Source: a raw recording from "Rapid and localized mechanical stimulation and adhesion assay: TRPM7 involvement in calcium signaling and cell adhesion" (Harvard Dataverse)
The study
The authors vibrate the soft gel beside single human umbilical vein endothelial cells (HUVECs) with a glass probe and record intracellular calcium, comparing gel coatings in one series and TRPM7 siRNA with non-targeting siRNA in another.

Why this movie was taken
It is one of many single-field recordings, from the non-targeting (control) siRNA group; siRNA was given 2 days earlier. Cells are on fibronectin-coated 20 kPa polyacrylamide at 37 C. Left: DIC. Right: same field, YPet/ECFP ratio of the Cameleon calcium sensor (higher = more calcium), log colours: blue <=1.5, cyan 2.0, green 2.7, yellow 3.7, red >=5. Brightness follows sensor fluorescence; colour in dim areas is unreliable. 40x widefield, about 0.4 µm per pixel (inferred), no scale bar. 32 unevenly spaced frames over 621 s: frames 1-7 every 30 s (0-180 s), frames 8-25 about 5-11 s apart (283-411 s), then every 30 s. One stimulus was logged between frames 7 and 8: the probe was set near the cell edge, vibrated briefly (about 207 Hz) and lifted. Vibration is not filmed and probe position is not logged. Images are smoothed and background-subtracted, with no bleach or drift correction.

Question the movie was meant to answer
Does the calcium ratio in the cell differ before and after the probe vibration, and if so where and for how long?

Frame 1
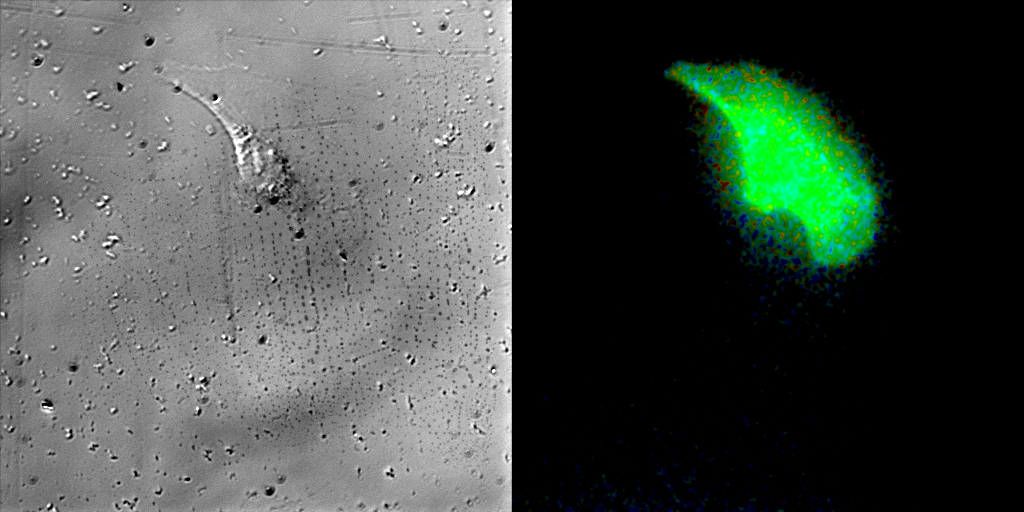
A single endothelial cell sits at rest, its cytosolic calcium low to moderate and nearly even before any stimulus. The Cameleon ratio is about 2.3-2.7 throughout the well-lit cell body, with no hot spot or wave; the speckled extremes at the thin margins come from too little sensor signal to read. One frame cannot show whether this baseline is steady.

The HUVEC is elongated, about 100 µm long, with a narrow tail at one end and a broad, flat sheet at the other. DIC shows mainly the tail and the thick, granular central region, probably around the nucleus, while the sensor reveals the thin sheet. This shape suggests front-rear polarity, though no migration is shown yet.

Endothelial cells keep cytosolic calcium near 100 nM by pumping it out of the cell and into the ER. In other work, force passed through fibronectin-bound integrins and the actomyosin skeleton can open stretch-sensitive channels or trigger IP3-driven ER release. Cameleon reports the rise because calcium-bound calmodulin folds onto its partner peptide, increasing FRET from ECFP to YPet.

The experiment will shake the gel beside the cell, testing whether matrix-borne force alone raises calcium. TRPM7, a candidate channel, should be intact in this non-targeting control.

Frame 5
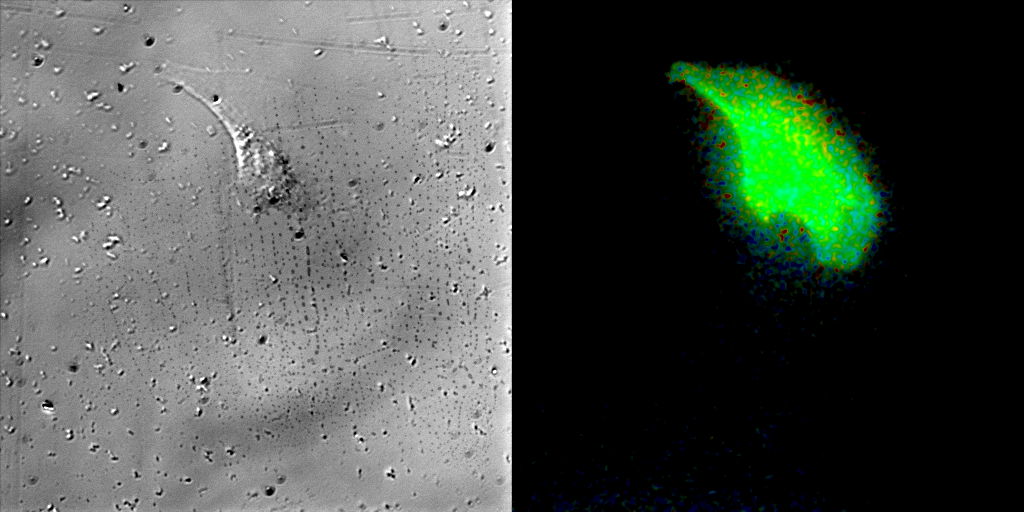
The cell has not fired a calcium transient before the stimulus, but its resting calcium is not perfectly flat. The Cameleon ratio in the central body edges up from about 2.6 to 2.7 by 90 s and then levels. The flank on the body's convex side climbs further, from about 2.65 to 2.9, while the broad end stays near 2.5. By the stated 30 s schedule, this fifth frame falls at about 120 s, not 80 s.

A slow, shallow rise with no travelling front suggests that slight leak or entry is outpacing pumping, most of all in the convex flank. Large-scale IP3-driven ER release would usually be faster and larger. Uneven bleaching of ECFP and YPet could also shift the ratio, but the broad end, where the sensor is about as dim, rises much less, which argues against bleaching or sparse signal alone.

The tail and the granular central region stay in place to within about a micrometre, so no migration or contraction accompanies this rise. Any response to vibration must exceed this moving calcium baseline.

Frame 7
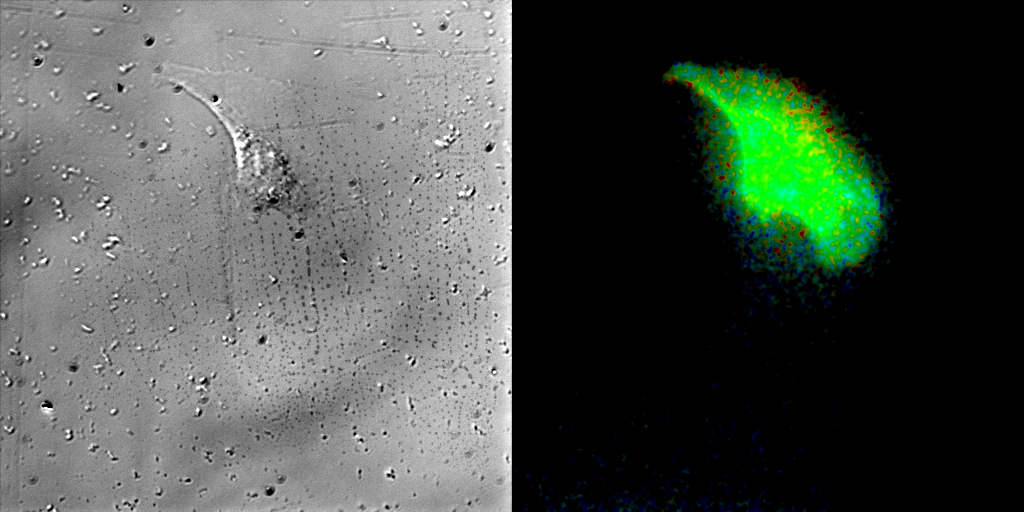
The cell keeps the calcium of its main body near rest, and the slow upward drift noted earlier has levelled off there. The Cameleon ratio stays about 2.7 through the well-lit body, with no transient or travelling front. By the 30 s schedule this is frame 7, at about 180 s, the last recorded before the probe vibration. Extrusion and ER uptake are therefore probably about balancing leak, although brief events between frames could be missed.

The convex flank is the exception, reaching about 3.0, while the broad end holds near 2.5. Single high specks come and go in this dim cytoplasm, but the average over the whole flank has risen across the recording, and the equally dim broad end has hardly followed. A regional calcium rise is therefore more likely than noise, though a background error in thin cytoplasm cannot be excluded.

The tail and granular centre barely move. A response to vibration would have to stand out against this baseline, ideally as a coherent change in the bright body.

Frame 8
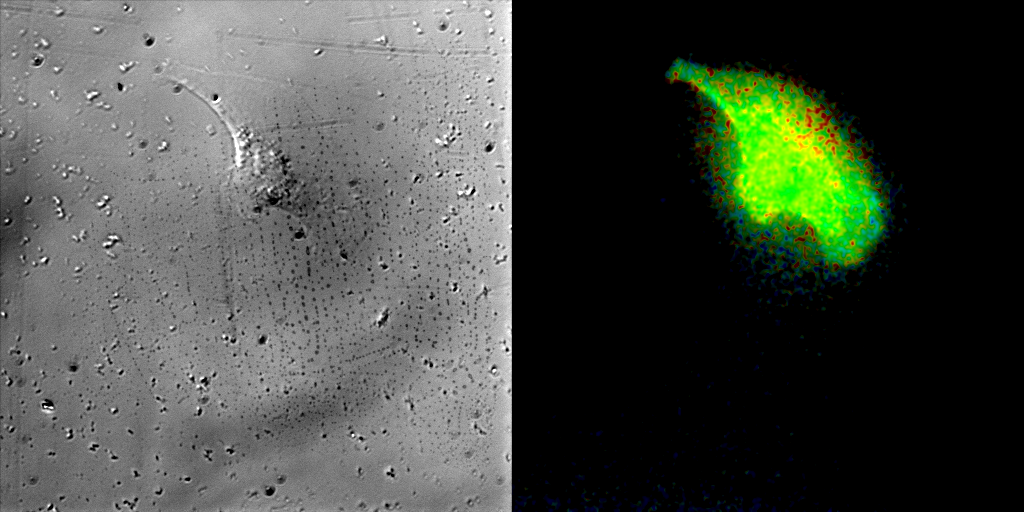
The cell now holds clearly more cytosolic calcium than before the stimulus, though far from the top of the sensor's displayed range. By the stated schedule this is frame 8, at about 283 s, the first after the probe vibration. The Cameleon ratio has climbed from about 2.7 to 3.1 through the well-lit body, about 15%. The convex flank reads highest, near 3.4, having started higher; the broad end rises less, to about 2.7, and the tail tip only slightly. Because bright cytoplasm changed too, sparse signal cannot explain it.

Entry through force-sensitive channels, perhaps including TRPM7, or IP3-driven ER release could both produce this. In earlier HUVEC work with gel vibration, removing external calcium abolished most responses, while blocking PLC or emptying the ER left mainly local ones (PMC3203865). With 103 s between frames, I cannot tell a slow climb from the falling phase of a larger, missed peak, nor locate a starting point. The step is about four times what the earlier drift would have added, but spontaneous calcium activity remains possible.

The cell stays attached, with no gross retraction, but the notch in its concave margin is wider: the notch wall toward the broad end has drawn back by about 2-4 µm while the lobe beside the granular centre extends by 1-2 µm. The tail's weaker DIC contrast is probably a focus change.

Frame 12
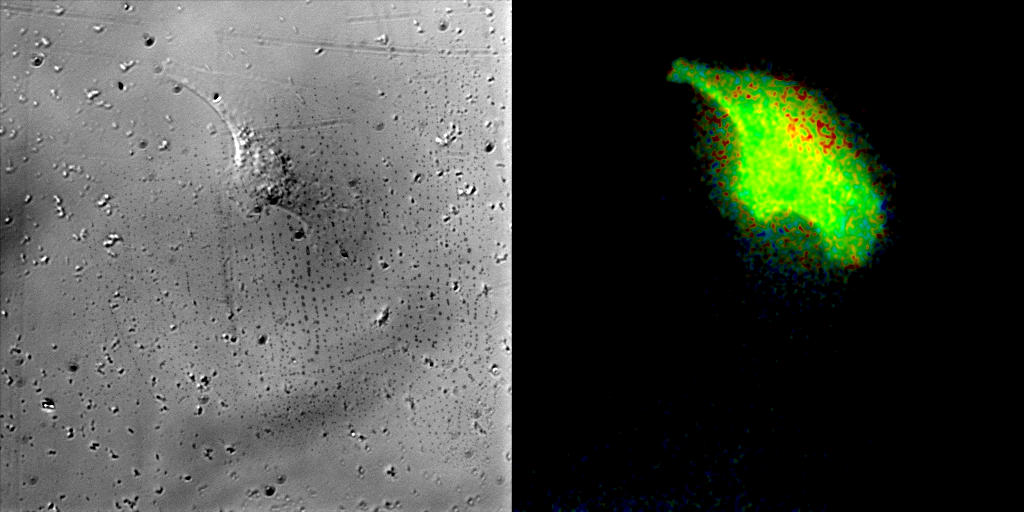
The cell holds its calcium near the raised level seen just after the vibration, with no second transient and no travelling front. The Cameleon ratio stays at roughly 3.1-3.2 in the bright central body, and the broad end still reads lower, near 2.8. By the stated schedule these frames run from 283 to 312 s, so a plateau is shown for that half minute alone.

The lack of visible decline weakens my earlier idea that 283 s caught the steep falling phase of a large peak, although a peak that had already settled onto a plateau remains possible. Continued entry balanced by pumping could hold such a level, as could a spontaneous shift in resting calcium, and nothing here identifies TRPM7. Single high specks along the convex side and in the thin concave notch change from frame to frame where sensor is sparse, so they are not separate calcium events; the convex flank as a whole stays steady at about 3.4. The cell's outline stays put, with no sign of contraction.

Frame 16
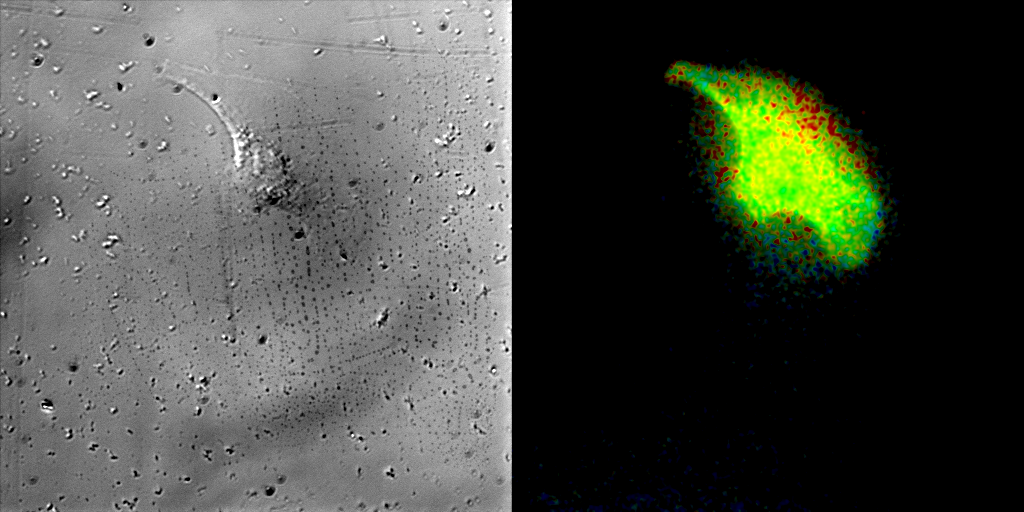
The cell's calcium is creeping up again rather than holding a flat plateau, and it now reaches its highest recorded level. The Cameleon ratio in the bright body moves from about 3.2 to a peak near 3.4 at 335 s, then slips to 3.3 at 341 s, the last frame here. By the stated schedule this is frame 16, about a minute after the first post-vibration frame.

All the well-lit cytoplasm rises together, the broad end less, to about 2.95, with no front or spike. Slight excess of entry over pumping fits this better than a regenerative IP3-driven release wave. The peak stands about a quarter above the last pre-probe level, and its gain within some 20 s is too fast for the earlier slow drift or for uneven bleaching, so calcium probably did rise. Whether the vibration or spontaneous activity drives it is not shown. The convex flank climbs with the body, to nearly 3.8; that cytoplasm is dim, but the flank's average moves smoothly.

The concave rim is still faint in DIC while the sensor shows that edge in place, so the cell has probably not retracted; focus likely changed.

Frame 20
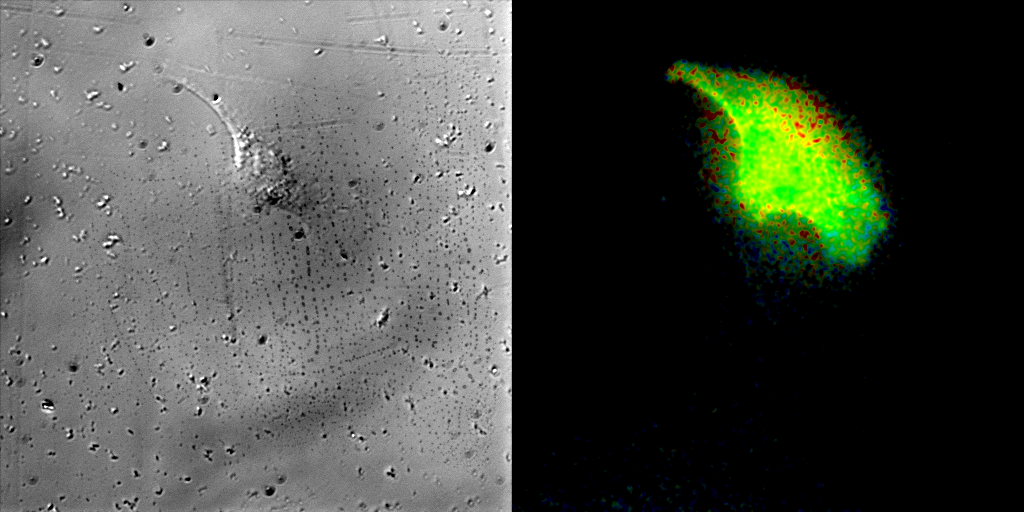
The cell's calcium has stopped creeping up and is easing back slightly, so extrusion and ER uptake are probably now matching or slightly exceeding entry. The Cameleon ratio in the bright central body slips from about 3.3 to 3.2, still well above the pre-probe level. The broad end eases from about 2.9 to 2.75 and the convex flank from about 3.6 to 3.4. By the stated schedule this is frame 20, at 375 s, 34 s after the previous note.

The change is small, and the body is almost flat over the last three frames, but a halt after a peak further weakens steady bleaching or one-way drift as an explanation for the whole rise. A weak, slow response to vibration fits, as does spontaneous wandering of resting calcium. No wave or spike appears, so large-scale IP3-driven ER release is not seen here.

Single high specks on the convex flank come and go in dim cytoplasm, and the cell keeps its outline, with no contraction.

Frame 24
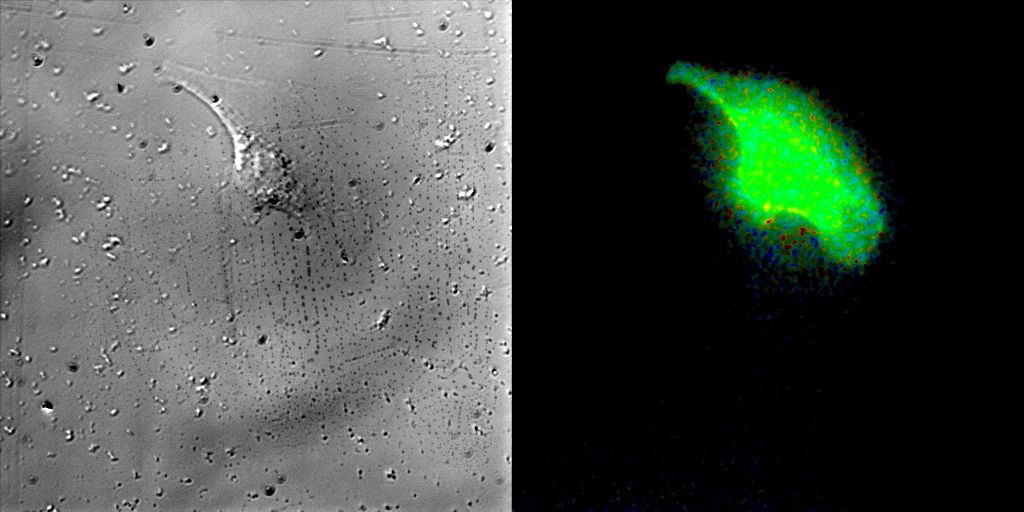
The cell is now clearing calcium, and the easing has become a real decline back to its pre-stimulus level. The Cameleon ratio in the well-lit body falls stepwise from about 3.2 to 2.7, and the broad end and tail drop to about 2.5. By the stated schedule this is frame 24, at 404 s, so the fall takes about 29 s and the rise was recorded for roughly two minutes.

The decline is spread over the body, as expected if membrane pumps and ER uptake outpace a waning entry, but it may not be simultaneous. By 389 s the convex flank has lost most of its excess and the main body about two thirds, while the broad end has barely begun; it drops by the next frame. Clearance may therefore reach the broad end some seconds late, although its small change makes this timing uncertain. This reversal makes one-way bleaching or drift a poor explanation for the whole rise. The convex flank, from about 3.45, ends level with the body, so its earlier excess behaved like calcium rather than fixed noise.

A mild response to vibration fits, but so does spontaneous wandering. DIC contrast of the tail sharpens too, yet it had already recovered nearly as far at about 352 s while the ratio was still high, so focus alone is unlikely to explain the fall. A thin strip along the concave rim stays nearer 3.

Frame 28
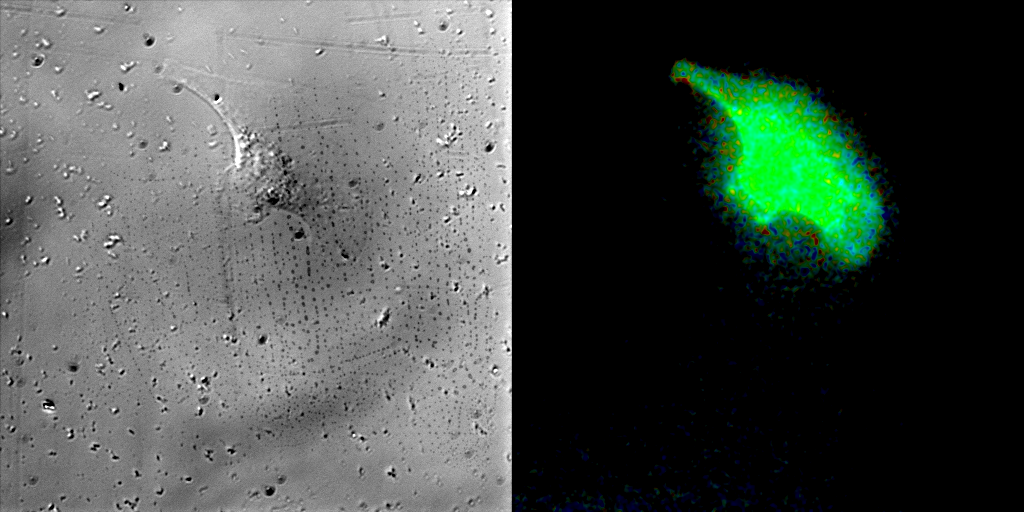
The cell keeps lowering its cytosolic calcium, passing below the level just before the probe and back to about where the recording began. The Cameleon ratio in the bright body slips from about 2.6-2.7 to roughly 2.4-2.6, and the broad end to about 2.3-2.5. By the stated schedule this is frame 28, near 500 s. Most of the fall comes by about 440 s, with only a slight further decline after that.

The body falls together, as if extrusion and ER uptake slightly outpace entry. In other cells, calmodulin-activated membrane pumps stay active after calcium falls and can produce an undershoot, so that is possible here. Equally, resting calcium may simply wander, or YPet may be bleaching faster than ECFP; ending below the pre-probe level makes a simple rise-and-recovery response less certain.

The concave rim strip I noted near 3 has vanished and now reads no higher than the body, so it was probably an edge or focus effect. The cell stays attached and keeps most of its outline, but the lobe beside the granular centre pushes out by about another micrometre and shows a rounded border, probably a slow protrusion.

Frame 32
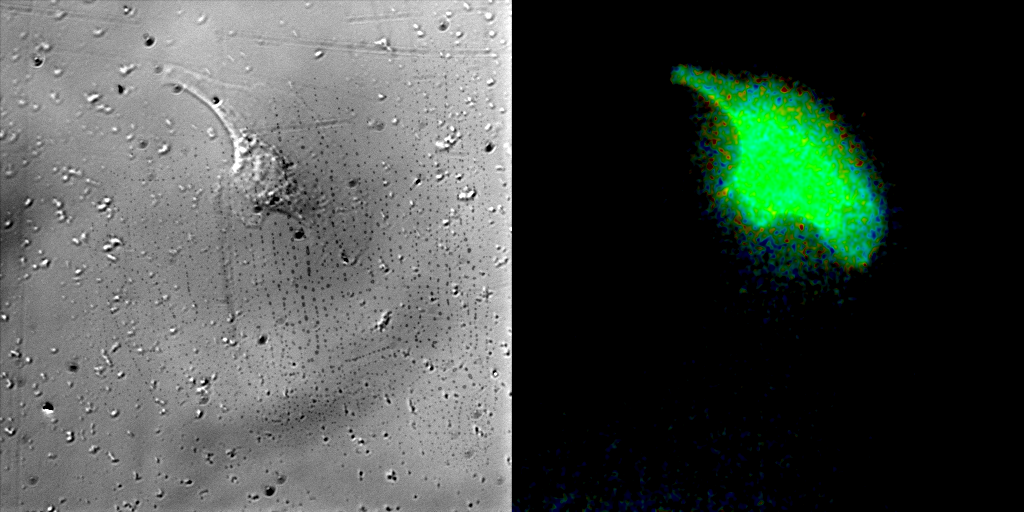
The cell has settled at a low resting calcium and stays there to the end of the recording, about 500 to 621 s by the stated schedule. The Cameleon ratio in the well-lit body hovers at about 2.5-2.65 and the broad end reads slightly lower. A small whole-cell uptick near 560 s is gone by the next frame, so it counts as flicker. Entry and leak are probably again balanced by membrane pumps and ER uptake.

The ratio has stopped falling and matches its value at the start, so the undershoot I suggested earlier looks more like a return to the starting baseline, and continuous bleaching is a weaker explanation for the decline.

The lobe at the concave margin keeps advancing; since the start its side has moved out by about 5 µm while the notch has widened toward the broad end. This is probably slow actomyosin and protrusive remodelling. Part of it came before the probe, so it is not clearly a response.

Overall, this control cell shows a body-wide rise of about 15% at the first frame after vibration, climbing to about a quarter above the pre-probe level 50 s later, and reversed by 404 s, with no wave, spike or local origin seen. It far exceeds single-frame flicker, but the pre-probe drift and the 103 s gap leave spontaneous wandering possible, and nothing here isolates TRPM7. The cell remains attached, with no gross retraction.

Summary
Endothelial cells keep cytosolic calcium low by pumping it out and into the ER. Force reaching them through the matrix can, in other work, open channels or trigger ER release. Times here follow the stated schedule.

This HUVEC began with a nearly even Cameleon ratio of about 2.6, drifted up by about 90 s, and levelled near 2.7 before the probe, while its convex flank kept rising to about 3.0. At 283 s, the first frame after vibration, the well-lit body read about 3.1. It stayed raised, peaked near 3.4 at 335 s, eased to 3.2 by 375 s, then fell in about 29 s to 2.7 at 404 s. From about 440 to 621 s it held at 2.5-2.65, its starting level.

The well-lit cytoplasm rose without a visible wave or spike, the broad end less, and fell perhaps slightly later at the broad end. Modest entry later outpaced by pumps and ER uptake would fit, but the source is unseen. In earlier HUVEC work with gel vibration, most cells responded globally; the responses needed external calcium, and their spread across the cell needed PLC and ER stores (PMC3203865). The cell stayed attached, with no gross retraction, while its concave margin slowly changed shape.

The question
Yes, the ratio differs, but the cause is only partly settled. It is higher at 283 s (frame 8) than at 180 s (frame 7), about 3.1 against 2.7, roughly 15%, and about a quarter higher at the 335 s peak (frame 15). The rise spans the well-lit body, is weaker in the broad end, and reads highest on the dim convex flank, which was already elevated. It is recorded for about two minutes, could have begun at any time in the 103 s gap, and is back at the pre-probe level by frame 24 (404 s). Later frames stay near the starting level.

The step is several times larger than the pre-probe drift would add in that gap, and focus does not track it: DIC contrast of the tail is equally weak near 283 s and 500 s, with the ratio high and then low. Three other recordings with the same control siRNA differ. One saturates the ratio scale at the first post-probe frame and recovers within about 25 s, one rises to about 3.2 and falls over about a minute, and one shows no rise after either of two vibrations although it wandered between 2.2 and 2.6 beforehand. A vibration response is therefore plausible here, but spontaneous wandering is not excluded. A brief early peak or local origin could have been missed, and control cells alone cannot test TRPM7.

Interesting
1. The convex flank's ratio began rising before the probe, climbed to nearly 3.8 with the body, and then fell level with it, at least as early as the body. Thin cytoplasm has more membrane per volume, so entry and extrusion could both act faster there. Confidence is moderate that the flank differs, since the equally dim broad end did not follow, but low on the cause. Test with a brighter sensor, a calcium-insensitive control and calcium-free medium.

2. The broad end read lower than the body throughout the recording. If it is the cell's front, this could reflect the low-front calcium gradient reported in migrating cells and attributed to stronger membrane pumping there (reviewed in PMC4421034), or simply background error in a thin sheet. Confidence is moderate that the ratio differs, low that calcium does. Test by calibrating with ionomycin and tracking migration direction.

3. The concave margin beside the granular centre is remodelled: a lobe advances about 5 µm over ten minutes and the neighbouring notch widens by several micrometres toward the broad end, with a clear step across the probe interval. Some of this movement precedes the probe. Local protrusion with slow actomyosin remodelling is likely, but a link to vibration or calcium is a guess. Confidence is moderate for the shape change, low for its cause. Test with membrane and actin labels and unstimulated cells.

